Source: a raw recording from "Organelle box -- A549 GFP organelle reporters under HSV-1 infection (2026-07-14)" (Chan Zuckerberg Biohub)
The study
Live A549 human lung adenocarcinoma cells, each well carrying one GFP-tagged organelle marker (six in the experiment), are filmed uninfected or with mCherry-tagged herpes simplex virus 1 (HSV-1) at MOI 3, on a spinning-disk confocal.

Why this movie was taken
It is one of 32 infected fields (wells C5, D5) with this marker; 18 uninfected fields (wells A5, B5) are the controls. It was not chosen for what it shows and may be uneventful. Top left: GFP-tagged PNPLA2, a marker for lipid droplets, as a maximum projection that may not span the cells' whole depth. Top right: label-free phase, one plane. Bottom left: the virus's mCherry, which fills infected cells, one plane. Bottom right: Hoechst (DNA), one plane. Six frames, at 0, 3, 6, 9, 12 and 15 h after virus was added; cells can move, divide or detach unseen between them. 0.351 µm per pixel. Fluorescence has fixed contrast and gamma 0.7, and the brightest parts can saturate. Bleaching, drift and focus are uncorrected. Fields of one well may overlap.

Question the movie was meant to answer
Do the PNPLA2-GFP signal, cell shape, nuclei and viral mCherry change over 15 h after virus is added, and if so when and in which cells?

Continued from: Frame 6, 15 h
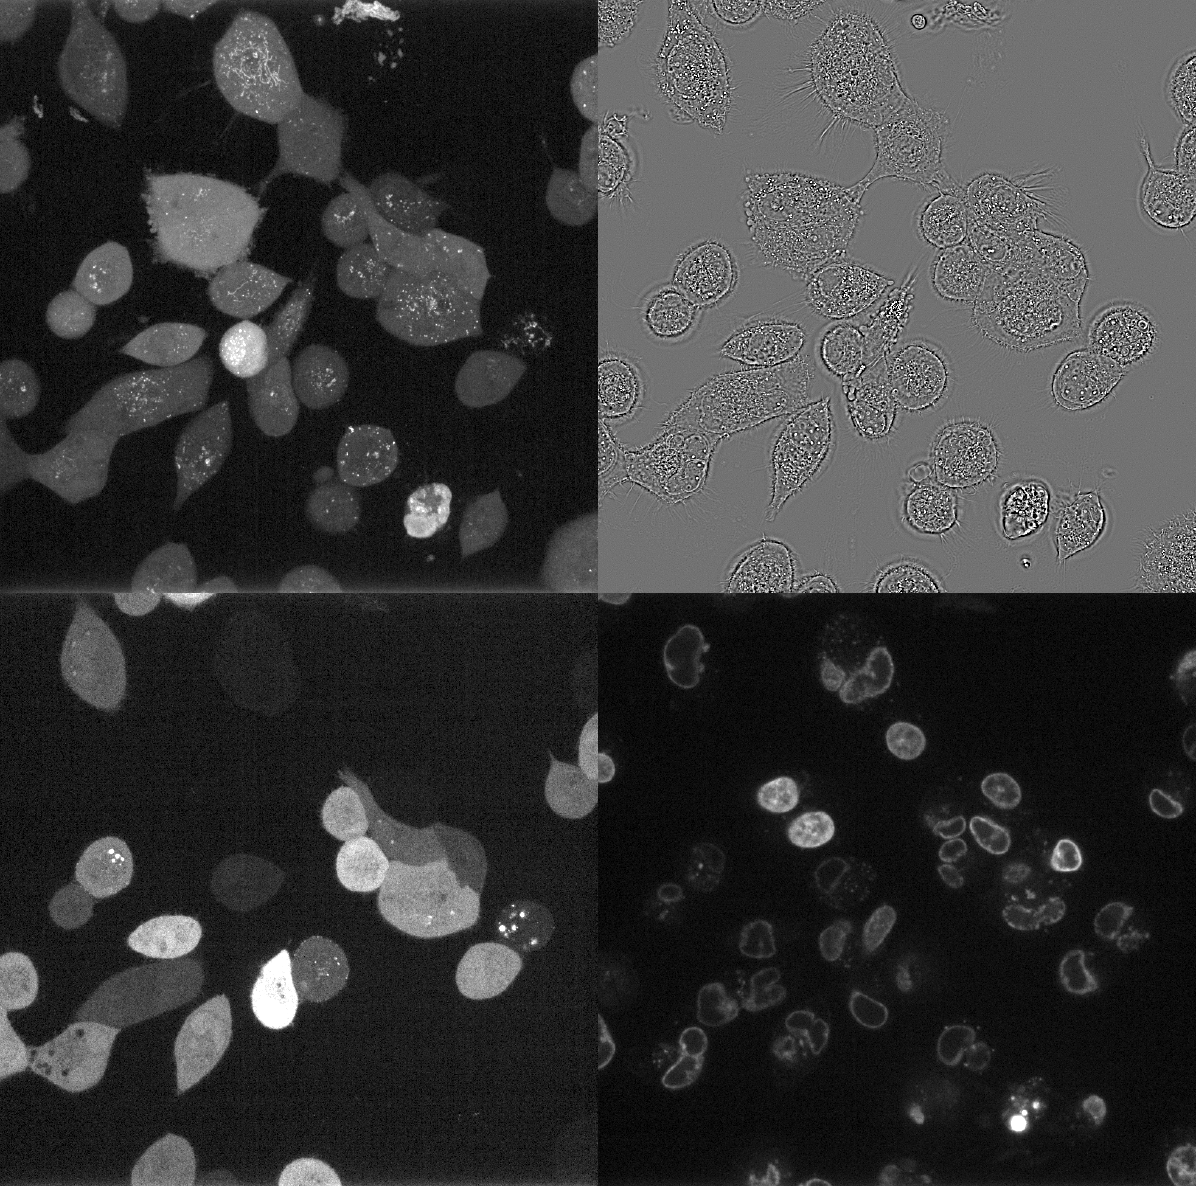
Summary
These A549 cells store neutral fat in droplets, where the lipase PNPLA2 starts triglyceride breakdown; its GFP tag reports location, not activity. HSV-1 commandeers the nucleus, and mCherry reports when its gene expression becomes detectable.

At 0 h, spread islands carry scattered PNPLA2 puncta over a variable diffuse pool. By 3 h cells retract and contacts open, with no visible mCherry. The large cell and one or two edge cells turn faintly positive at 6 h; about a dozen cells are clearly positive at 9 h, with some five barely so, and about two dozen at 12 h. By 15 h most positive cells are brighter and new ones appear. Variable viral dose, entry or cell state probably staggers this onset.

Nuclei become hollow, with Hoechst at the rim, first in the large cell at 6 h and in many cells from 9 h, probably as replication compartments displace chromatin. Rounding becomes common, and the area covered by cells falls by about 40%. One mCherry-dark cell dies between 6 and 9 h, probably by apoptosis, and its DNA fragments by 12 h; a second may follow. PNPLA2 puncta persist in many infected cells, while a few show curved strands. The brightest pair stays mCherry-dark with filled nuclei.

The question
Cell shape changes first, across the island at 3 h, in cells whose infection status is unknown. In three uninfected fields cells instead spread by 29-45% over 15 h, with no mCherry and almost no rim-like nuclei; two other infected fields retract, express mCherry and hollow their nuclei as this one does. Retraction and nuclear change therefore go with exposure to virus, but the first retraction could still come from the inoculum: in HeLa cells visible HSV-1 damage was reported only from 8-10 h (PMC6249643). mCherry rises from 6 h, spreading cell by cell through 15 h. Nuclei become rim-like mainly in positive cells, although two cells show this before or without visible mCherry. PNPLA2 has no uniform response, and fewer bright puncta over time are seen in uninfected fields too, so that decline cannot be credited to infection. Whether the deaths are viral is unresolved. Three-hour gaps, and single planes for nuclei and mCherry, limit the order of events.

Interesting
1. PNPLA2 forms curved strands near mCherry onset in the lower-right cell (9 h), elongated lower-left cell (12 h) and upper cell (15 h), and later after onset in a round cell (12 h). Similar strands occur in both other infected fields; uninfected cells show mainly arcs around the nucleus. Droplets may align on microtubules, or the enzyme may enter membranes. Confidence is moderate for the pattern, low for its timing and cause. Image every 10 minutes with a neutral-lipid dye and ER and microtubule markers.

2. The two brightest cells at the centre stay mCherry-dark, but a third member of their cluster and a bright cell below them are positive by 9 h. Across three infected fields at 9 h, 35% of nuclei in the top quarter for GFP were positive against 50-57% in the rest, and the overall trend was not significant. High expression might impede infection, or viral shutoff might dim GFP. Confidence is low. Relate 0 h GFP to mCherry onset across fields, then titrate PNPLA2 and include GFP alone.

3. Rounding and, in two cells, chromatin rims precede or lack visible mCherry, so mCherry may lag infection. Confidence is moderate for the order, low for rounding's cause. Stain ICP4 and ICP8 in cells fixed at 3-12 h, with uninfected and inactivated-virus controls.

